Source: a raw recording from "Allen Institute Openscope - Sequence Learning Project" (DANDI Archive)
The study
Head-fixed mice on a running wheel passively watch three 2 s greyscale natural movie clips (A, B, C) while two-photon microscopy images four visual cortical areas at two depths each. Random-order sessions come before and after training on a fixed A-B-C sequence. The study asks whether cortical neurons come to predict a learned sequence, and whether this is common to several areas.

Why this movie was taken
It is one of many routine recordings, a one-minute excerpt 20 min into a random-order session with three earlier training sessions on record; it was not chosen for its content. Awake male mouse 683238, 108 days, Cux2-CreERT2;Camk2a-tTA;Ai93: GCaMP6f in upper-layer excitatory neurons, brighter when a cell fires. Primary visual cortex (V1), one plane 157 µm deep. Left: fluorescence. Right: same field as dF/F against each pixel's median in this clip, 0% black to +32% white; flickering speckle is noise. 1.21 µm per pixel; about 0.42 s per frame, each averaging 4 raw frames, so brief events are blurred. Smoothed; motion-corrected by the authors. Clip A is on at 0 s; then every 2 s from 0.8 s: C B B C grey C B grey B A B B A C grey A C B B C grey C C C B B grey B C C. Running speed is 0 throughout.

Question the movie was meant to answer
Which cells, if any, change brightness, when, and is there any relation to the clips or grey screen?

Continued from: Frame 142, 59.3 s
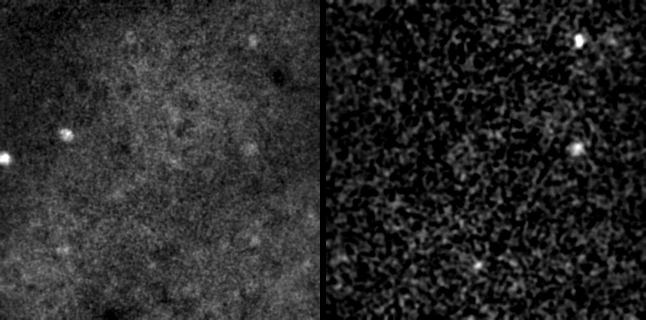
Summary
Upper-layer pyramidal neurons in V1 each prefer particular visual features. A natural clip should therefore drive a few cells briefly, each at its own moment, and GCaMP6f reports that firing as calcium entry and clearance. Here a mostly quiet population passed activity between small, clip-specific sets. Clip B engaged a right-of-centre neuron every time (for example 6.3, 18.1, 22.3, 38.3, 52.2 and 56.4 s), usually with an upper-flank cell following late. Clip C recruited staggered cells: an upper-corner neuron led (1.7, 7.6, 11.4, 43.3, 47.5, 59.3 s), a low neuron and one below the bright pair followed (11.8, 27.8, 45.9, 48.0 s), and a right-flank neuron often came late (44.2, 46.3 s). An upper-right neuron appeared late in A (20.2, 26.5, 32.4 s). Most grey frames were quiet, but an edge neuron's burst during B at 3.4-3.8 s and a right-edge burst in grey at 54.3 s looked unlocked. Immediate repetition caused no obvious loss of the main responses. The plane-wide glow also varied with the clips.

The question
Largely answered for these clips. Several neurons change brightness with clear relation to them. The right-of-centre neuron responds in all eleven B showings, peaking 1.2-1.7 s in, though weakly at 14.3 s; the upper-flank cell is clear in nine. The upper-corner neuron responds in all eleven C showings, 0.4-1.0 s in. The low neuron and the one below the bright pair are each clear in eight of the ten complete Cs, and the right-flank cell in five. Evidence for A is thinner: the upper-right neuron fires late in three of four. Grey recruits few cells, though 53.0 and 54.3 s are exceptions. Responses persist after A, B, C or grey, which favours feature tuning. The trained order gave no visible gain: the right-of-centre neuron after A matched its usual peak, and the upper-corner neuron after B was no stronger than after other stimuli. One and three such trials, and coarse sampling, leave learned prediction unresolved.

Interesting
1. A loosely coupled group. An upper-field neuron with right-flank and bottom-edge companions was active just after B gave way to A (18.9 s) and to grey (53.0 s), and more weakly late in A (32.4 s), but not after most Bs. It may be a delayed response to B's last features, or shared internal drive. Confidence is low. Many repeats of B cut short, and a search for this group in long grey periods, would separate these.

2. A glow tied to clip content. It fell late in B and C and was low mid-A. Dim and bright tissue changed by nearly the same amount and structures stayed sharp and in place, which favours added screen light over a depth shift. Yet it also rose during grey, about twice as much in bright tissue as in dim, as summed neuropil activity would. The pattern is fairly sure, its mixture of causes is not. Imaging with the screen shielded, or with a calcium-independent marker, would test this.

3. Persistently bright neurons. Two somata stayed bright. The edge one still burst at 3.4-3.8 s, but its companion, which shows no dark nucleus at this resolution, had no clear transient all minute. In other work neurons with GCaMP filling the nucleus respond less (PMC9699699); strong expression or raised resting calcium are alternatives. Their brightness is certain, its cause unknown. Lifetime imaging of calcium and a check for nuclear indicator would help.

